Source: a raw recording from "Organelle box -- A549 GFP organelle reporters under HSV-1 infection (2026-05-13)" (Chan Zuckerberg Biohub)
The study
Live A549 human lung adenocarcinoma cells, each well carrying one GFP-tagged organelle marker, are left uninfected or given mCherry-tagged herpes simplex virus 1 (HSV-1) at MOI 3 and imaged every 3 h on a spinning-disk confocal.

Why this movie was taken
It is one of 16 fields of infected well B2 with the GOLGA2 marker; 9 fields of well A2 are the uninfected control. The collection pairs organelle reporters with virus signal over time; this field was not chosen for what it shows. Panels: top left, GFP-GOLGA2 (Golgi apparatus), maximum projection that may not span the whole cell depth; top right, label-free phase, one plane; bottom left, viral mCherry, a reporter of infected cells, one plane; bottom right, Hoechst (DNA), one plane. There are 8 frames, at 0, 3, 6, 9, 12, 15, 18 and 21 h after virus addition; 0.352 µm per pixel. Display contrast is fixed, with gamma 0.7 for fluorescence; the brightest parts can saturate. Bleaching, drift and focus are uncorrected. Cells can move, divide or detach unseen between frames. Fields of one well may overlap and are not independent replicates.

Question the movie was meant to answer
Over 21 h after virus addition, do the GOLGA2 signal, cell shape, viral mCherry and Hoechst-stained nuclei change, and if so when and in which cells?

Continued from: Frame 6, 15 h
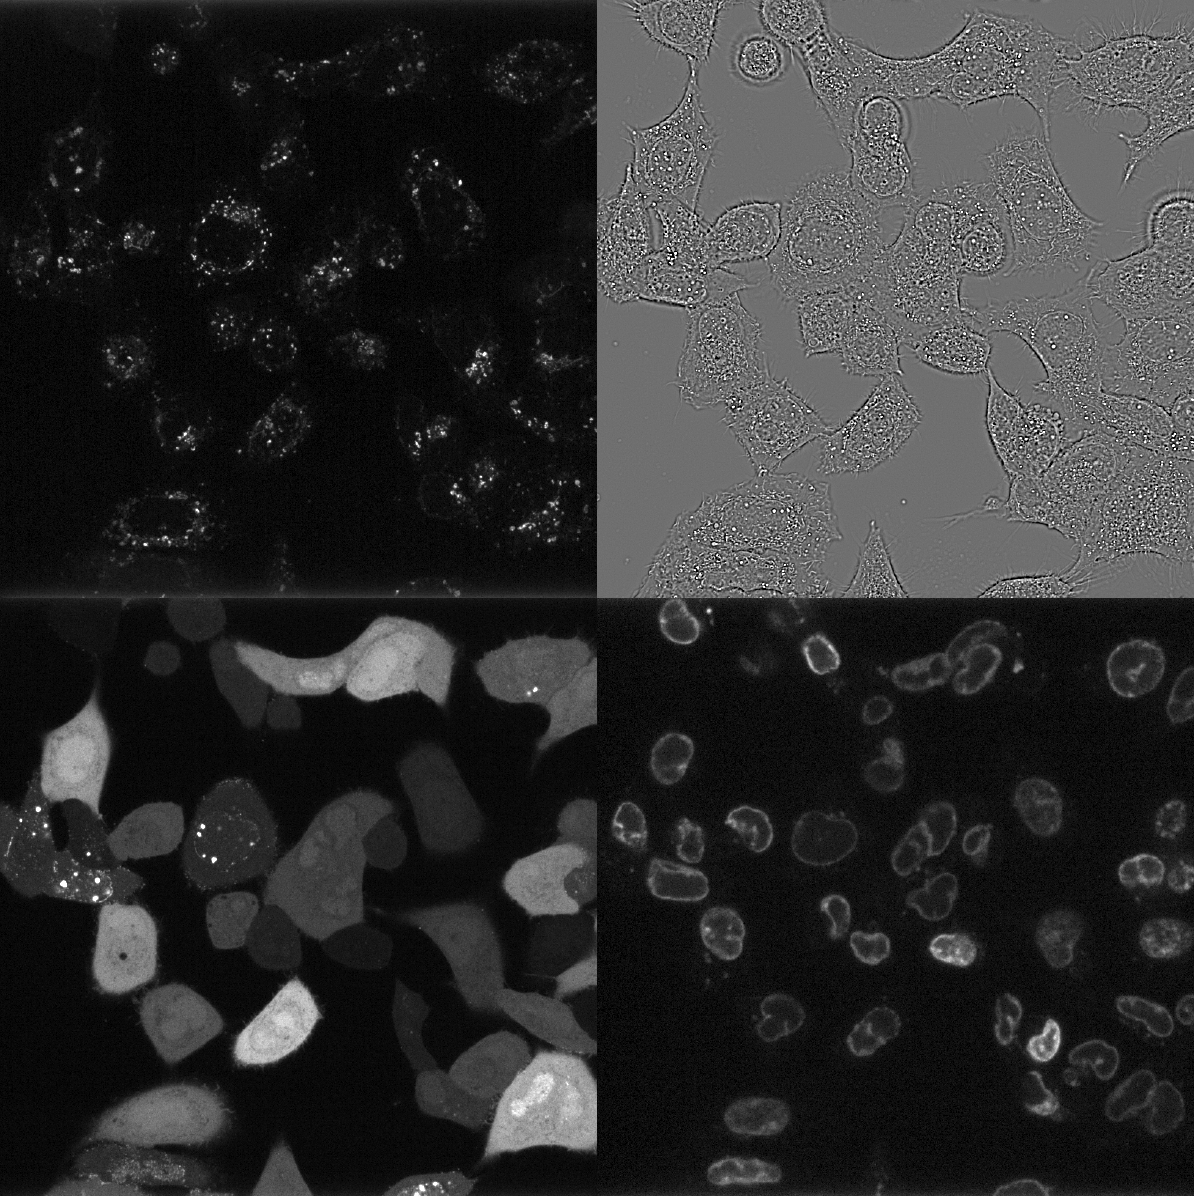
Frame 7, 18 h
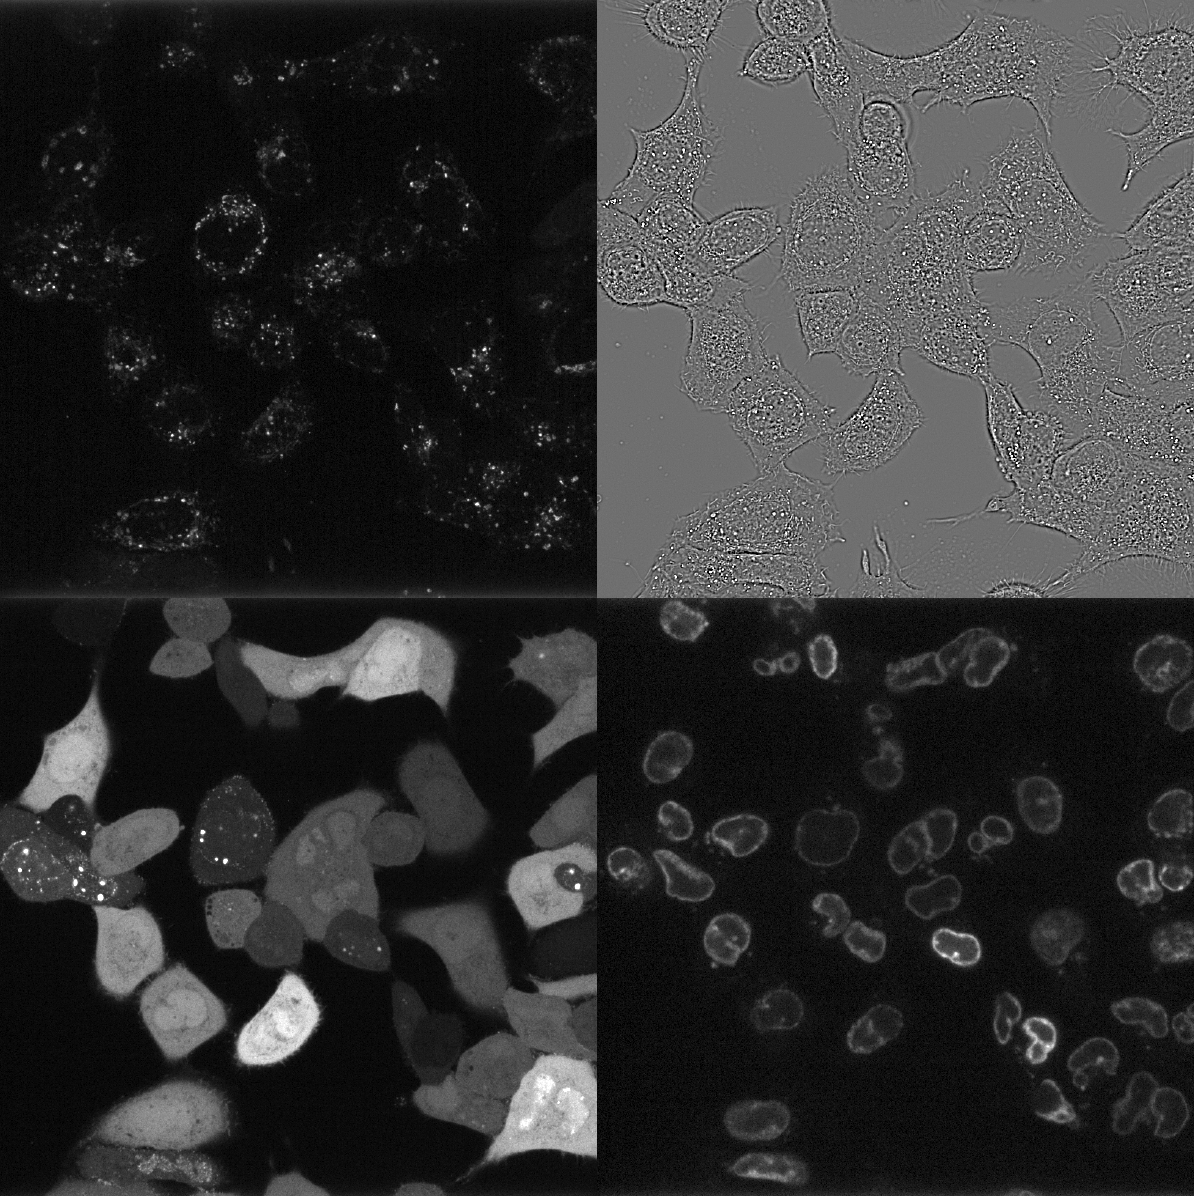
HSV-1-driven nuclear reorganisation is now catching up in the late starters, while established cells continue accumulating viral protein. In the central cell of the former Hoechst-bright pair, textured chromatin has given way to a bright rim with a clearer interior, and mCherry foci have appeared over the nucleus. Its partner, already marginated at 15 h, only now shows faint mCherry, so reporter brightness remains a poor measure of nuclear stage. In the diamond-shaped lower-left cell, mCherry now fills lobed areas of the nucleus, probably expanded replication compartments.

Golgi dispersal advances with this: that cell's GOLGA2 cluster has become scattered puncta, while the central-right cell keeps a loose group. Puncta are also dimmer: summed GOLGA2 signal has fallen by more than half since 0 h, against roughly 5 to 15% in two uninfected fields, so bleaching cannot be the main cause. Loss of GM130 protein is one possibility, as reported in HSV-1-infected endothelial cells (PMC6992570); spreading of the label below detection is another.

A rounded upper-left cell has re-spread as its mCherry rose. The fused central mass keeps even mCherry around three nuclei, with the separate small cells at its edge still sharply bounded. A bottom-edge cell has retracted, leaving fibres. Most cells remain attached.

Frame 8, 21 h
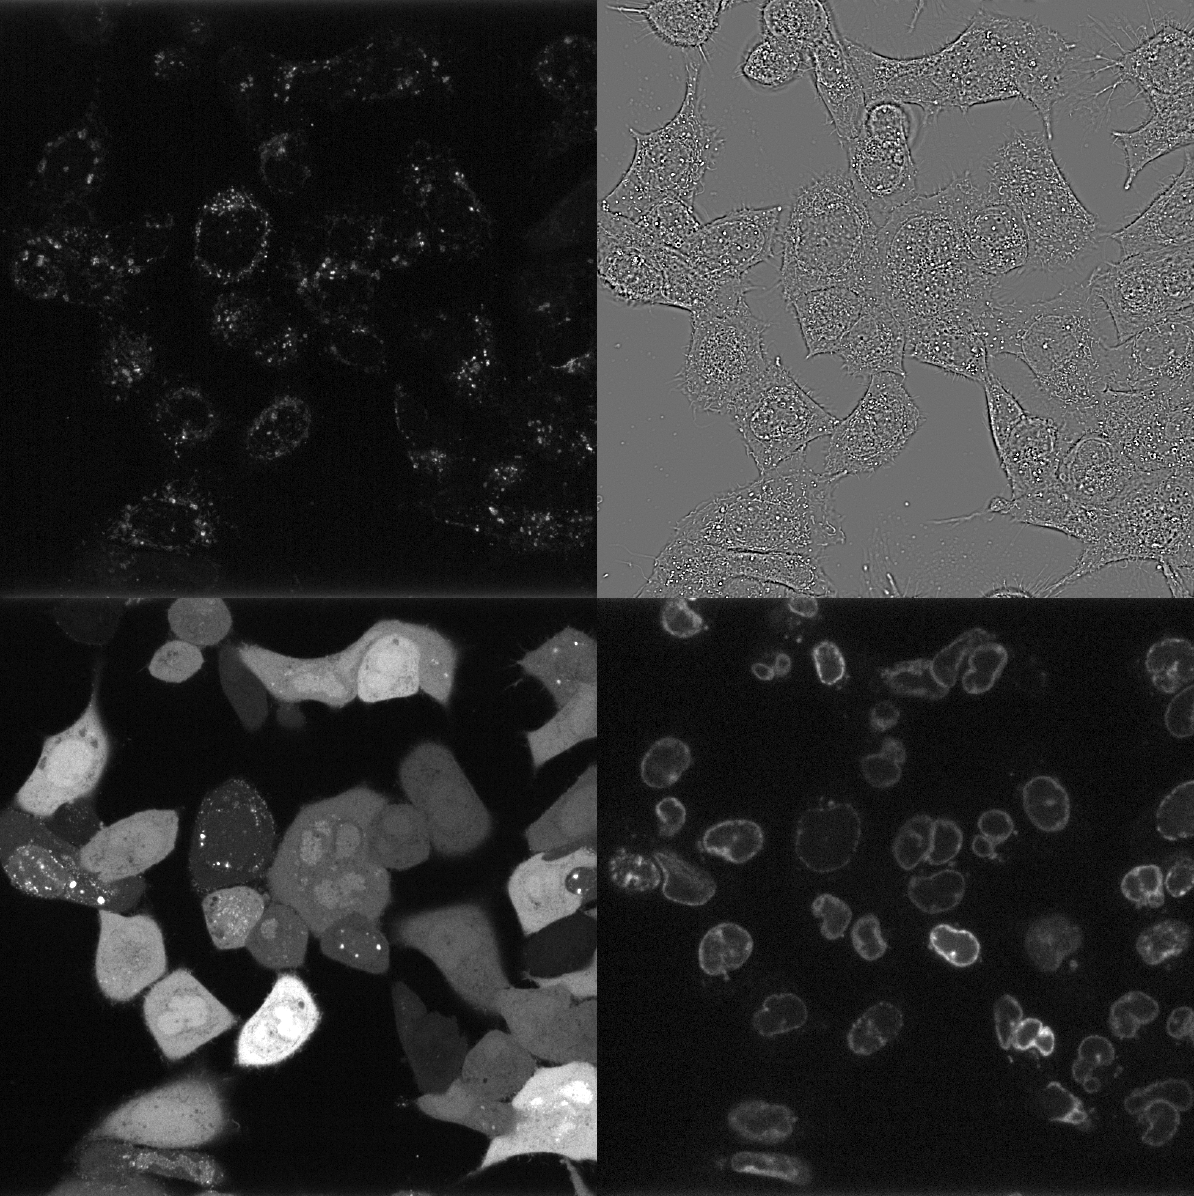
HSV-1 infection is now late and still uneven, with protein production and nuclear remodelling continuing in cells that mostly stay attached. The small vacuolated cell near the centre has brightened and filled with fine mCherry puncta, while its mCherry-free vacuoles persist, gathered toward one side. Its neighbour has gained an mCherry-rich nuclear patch, probably a replication compartment. In the centre-left cell, small puncta have multiplied around the nucleus and near the margin, consistent with capsid or tagged-protein redistribution, though release is not shown. Nuclei have also swollen, from a median of about 206 µm² at 3 h to 248 µm², whereas uninfected nuclei did not enlarge.

The central mass still shares even mCherry around three nuclei, which have shifted without boundaries appearing, strengthening the case for fusion. The Hoechst-bright pair's partner keeps a two-lobed nucleus with bright rims and clear interiors, as at 18 h, so margination persists there rather than death.

GOLGA2 puncta now ring the nuclei of the diamond-shaped cell and its bright neighbour, with no compact Golgi re-forming. Across the movie, nuclear clearing and Golgi scattering accompanied or preceded strong mCherry, while widespread detachment never appeared. Two uninfected fields kept juxtanuclear Golgi, textured nuclei and an ever-fuller cell sheet to 21 h, which supports attributing these changes to infection.

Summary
HSV-1 converts the host nucleus into a site of viral DNA replication and capsid assembly, then draws on secretory membranes for envelopment. At 0 h, most of these A549 cells had a compact juxtanuclear GOLGA2-labelled Golgi, textured chromatin and no mCherry. One small pair completed mitotic exit by 3 h. At 6 h a few cells made detectable reporter while some nuclei cleared toward the rim, as expected if replication compartments displaced chromatin. Many cells also retracted.

By 9 to 12 h viral expression had spread unevenly, marginated nuclei became common, GOLGA2 broke into puncta, and central neighbours had joined into one body with three nuclei, probably by virus-induced fusion. A lower-right cell probably divided around 9 h. Some rounded cells re-spread, but the sheet did not close again. By 15 h nearly every cell had some mCherry. Late starters marginated their chromatin by 15 to 18 h, and at 21 h GOLGA2 puncta surrounded several nuclei with little compact Golgi left. Unequal genome doses or secondary spread could explain the staggered onset. Most cells stayed attached, so the host persisted during extensive internal remodelling.

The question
Yes: all four features changed, and two uninfected fields of well A2 showed none of these changes. mCherry appeared at 6 h in a few cells, was clear in about 14 of 42 nuclei at 9 h (about 24 with faint ones) and reached nearly all by 15 h. Nuclear clearing began at 6 h, including in cells near mCherry background, and was widespread by 9 to 12 h; median nuclear area then rose to about 248 µm² at 21 h, from 206 at 3 h. GOLGA2 scattered in the clearest positive cell at 6 h and in many by 12 to 21 h; some faint cells kept clusters at 15 h. Its summed signal fell by about 60%, against 2 to 20% in the controls, so bleaching explains little of the loss. Bare substrate rose from about 20% at 3 h to 39% at 9 h and was still 33% at 21 h, while the uninfected sheets closed. The order within each cell is uncertain at 3 h sampling, and one infected and one control well cannot separate infection from well effects.

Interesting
1. Two reporter patterns coexist. The centre-left cell stays dim but carries foci and later fine puncta, while others fill with diffuse mCherry. This could reflect infection stage, blocked late assembly or mixed viral genomes; tagged capsid protein can itself aggregate in nuclei (PMC3432071). I am confident of the difference, not the cause. Capsid and ICP4 staining, plus plaque-purified virus, would test it.

2. Central neighbours with visible boundaries at 6 h shared one even mCherry signal around three nuclei from 9 to 21 h. In another field of this well, neighbours of unequal mCherry at 12 h had become one even body by 15 h. Syncytium formation by viral glycoproteins is the likeliest reading, with overlap still possible; my confidence is moderate to high. A membrane label with z-stacks, mixing of differently labelled cells, or a gB-deficient virus would test it.

3. Retraction between 3 and 9 h began before most cells showed mCherry and was only slightly reversed by 21 h. It may be an adhesion or cytoskeletal response to viral entry or to early viral genes before the reporter is visible. I am confident of the shape change and of its absence in the uninfected fields, but unsure of its cause. UV-inactivated virus wells, imaged every 15 minutes with actin and paxillin markers, would separate these.

